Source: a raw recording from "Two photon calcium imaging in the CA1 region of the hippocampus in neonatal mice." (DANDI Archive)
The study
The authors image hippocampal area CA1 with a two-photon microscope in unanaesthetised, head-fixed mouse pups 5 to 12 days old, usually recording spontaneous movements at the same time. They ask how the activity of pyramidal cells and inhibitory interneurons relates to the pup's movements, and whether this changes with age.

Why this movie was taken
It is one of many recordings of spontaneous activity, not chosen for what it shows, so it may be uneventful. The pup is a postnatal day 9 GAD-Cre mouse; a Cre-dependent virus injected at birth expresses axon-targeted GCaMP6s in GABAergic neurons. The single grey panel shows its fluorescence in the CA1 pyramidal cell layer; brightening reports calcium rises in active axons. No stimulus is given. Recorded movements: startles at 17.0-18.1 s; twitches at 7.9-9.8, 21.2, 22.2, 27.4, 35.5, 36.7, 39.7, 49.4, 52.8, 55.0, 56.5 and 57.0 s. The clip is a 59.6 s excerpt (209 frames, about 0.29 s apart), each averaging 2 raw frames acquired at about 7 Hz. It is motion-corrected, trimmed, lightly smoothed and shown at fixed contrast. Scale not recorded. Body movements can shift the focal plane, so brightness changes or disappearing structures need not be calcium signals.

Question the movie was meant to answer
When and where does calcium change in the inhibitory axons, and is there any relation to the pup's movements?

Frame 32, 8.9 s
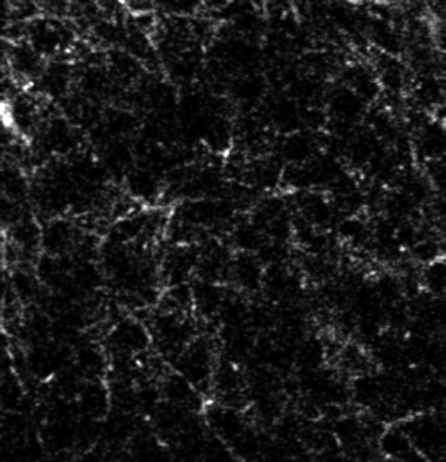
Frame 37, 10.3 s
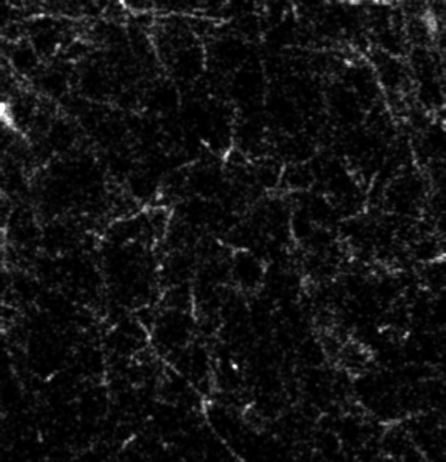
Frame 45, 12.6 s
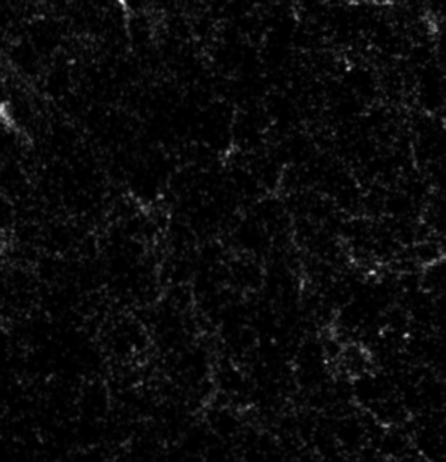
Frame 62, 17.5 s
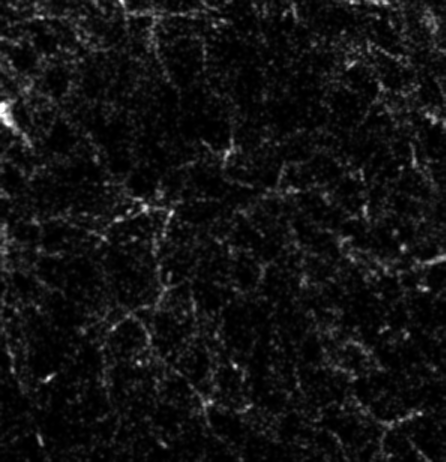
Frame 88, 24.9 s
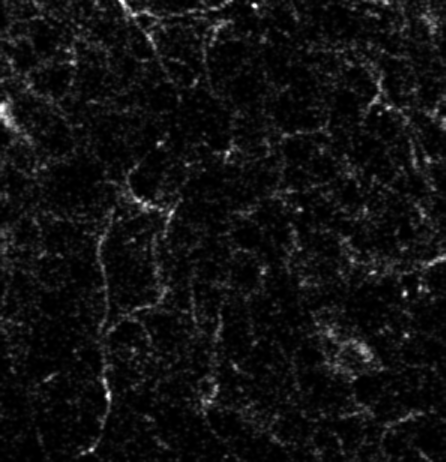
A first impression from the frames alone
Whether a movement is followed by a rise seems to depend on how bright the axons already were. Seen: all six apparent responses start from a low or dim state: 7.9 s (still dim at 8.3), 17.0 (low at 16.9), 21.2 (low at 20.6), 27.4, 36.7 (low at 37.0) and 52.8 s (low at 52.7). The twitches with little or no new rise (22.2, 35.5, 39.7, 49.4, 55.0 s) come while the axons are already raised. The notes describe each case but not this rule. Inference: a shared network event may leave interneurons or their inputs refractory, or calcium and sensor signals already high may hide a further increase. The simplest rival is regression to the mean, because lows at 4.0, 13.5, 31.2, 43.0 and 46.7 s also recover without a recorded movement. About a dozen movements cannot decide.

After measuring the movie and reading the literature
Movement response dependence on axon brightness remains unproven
In one minute from one nine-day-old mouse pup, inhibitory axons brightened more than expected around 10 of 13 movements, but whether they respond mainly when dim to begin with could not be decided, because dim signals tend to recover anyway and the apparent rule leans on two twitches.

The deciding test, whole recordings with isolated movements and level-matched quiet moments, could not be run: the clip holds 13 movements from one pup.

The inhibitory axons rise and fall together; one component carries 82% of the variance across 50 tiles. Are they recruited by movement only when quiet? By count, 4 of 4 movements from below or about the median level are followed by a rise, and 3 of 9 from above it. But the same rise follows 57% and 31% of all moments at those levels. The listed classes also nearly touch: 39.7 s fails from 71 while 27.4 and 7.9 s rise from 69 and 68. Twitches at 56.5 and 57.0 s, in neither list, occur very high and are followed by further increases, although that climb began just before.

So return to the mean explains most of the rule. The correlation of change with level (-0.61) is about what shifted movement times give (-0.44, p=0.26), and troughs without movements recover as far and as fast (9 against 7).

Movements do seem to add something. After adjusting for level and slope, 10 of 13 exceed prediction (6.6 expected, p=0.017), agreeing with the source's average increase. Against it, unadjusted change is at chance, a longer window weakens it (9 of 13, p=0.13), and the other axon movie shows none. Cause and direction are untested.

Whether the addition is larger from a dim state is undecided. All 13 movements give an interaction of -0.20 (p=0.23). It is strong before 53 s (-0.68, 0 of 400 shifts) and in the 8 isolated movements (p=0.019), but without 22.2 and 35.5 s the first becomes -0.16 (p=0.23), and without 35.5 s the second reaches p=0.11. One twitch sits on the peak left by another; the other falls in a collapse already under way. Either refractoriness or decay of a transient would look so. Injected effects were found in only 3-5 of 19 trials.

Could processing make it? Averaging two raw frames blurs timing to about 0.3 s, so order of movement and rise is uncertain; the excerpt limits counts and begins and ends in high states. Fixed contrast saturates few pixels, and in-plane motion is at most 0.3 px. Axial motion is unmeasured; a single plane could hide it.

Nearest opened papers are PMC9363116, for the average axon response, and PMC13449929, for responses depressed after spontaneous activity in preterm cortex. Only level dependence in CA1 inhibitory axons would be new, and it is unproven.

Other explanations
A. True state-dependent gating or refractoriness, about 25%. The needed test, full recordings with isolated movements and matched quiet moments, cannot be run here. For: before 53 s the interaction is -0.68 (0 of 400 shifts as low); whole clip after removing slow baseline -0.48 (p=0.037); the 8 movements with no other in the preceding 2.5 s give -0.82 (p=0.019). Against: all 13 movements give -0.20 (p=0.23), -0.44 with curvature terms (p=0.058); isolated movements without 35.5 s give -0.40 (p=0.11); before 53 s without 35.5 p=0.060, without both 22.2 and 35.5 -0.16 (p=0.23). 22.2 comes 1 s after 21.2, at the resulting peak; 35.5 falls inside a collapse begun by 35.2. The 53 s cut was chosen after seeing the data. Injected low-state-only responses were detected in 3 and 5 of 19 trials, so a null cannot exclude gating.
B. Calcium, sensor or display ceiling, about 5%. Against: at the five listed failures median tile levels were 34-67% of maximum, and few pixels saturate; the axons later reach 165-182. Single boutons were not tested.
C. Focus shift, about 5%. In-plane shifts are small and patterns mostly stable, but axial motion was not measured; 7.9 and 35.5 s are the least stable.
D. Local per-axon gating, little support: within-movement slope across 50 tiles -0.59 against null -0.55, p=0.30.

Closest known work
Nearest for this preparation: PMC9363116 (opened). Same axon imaging at P9-10; movement is followed by an average increase. Left as new would be only dependence on prior level, which is not established here.
Nearest for the idea: PMC13449929 (opened). In preterm human EEG, tactile responses shrink when the preceding 3 s resembled the evoked pattern (3.2 dB per unit for hand), less at 6-3 s; read as refractoriness. Differs: species, region, method, applied stimuli.
PMC10217913 (opened): in neonatal rat hippocampus, somatosensory stimulation evokes early sharp waves in about 33% of trials, so failures are normal. Differs: anaesthetised, LFP, no sorting by prior state in the passages read.
PMC3488699 (abstract only): size of evoked haemodynamic response depends on spontaneous phase at onset.

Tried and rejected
Simple correlation of change with level: significant alone, expected under shifted times. Regression on movement-free frames only: residuals unrelated to level (rho 0.07-0.23), but extrapolated at high levels. Movements near troughs: 5 of 13 within 0.45 s against 3.3 expected, p=0.21. Trough amplitude and speed, tile-wise slope, other movies: negative. Early-part interaction: depends on 22.2 and 35.5 s. Isolated movements: p=0.019, p=0.11 without 35.5 s. Many windows and models were tried; p values are uncorrected.

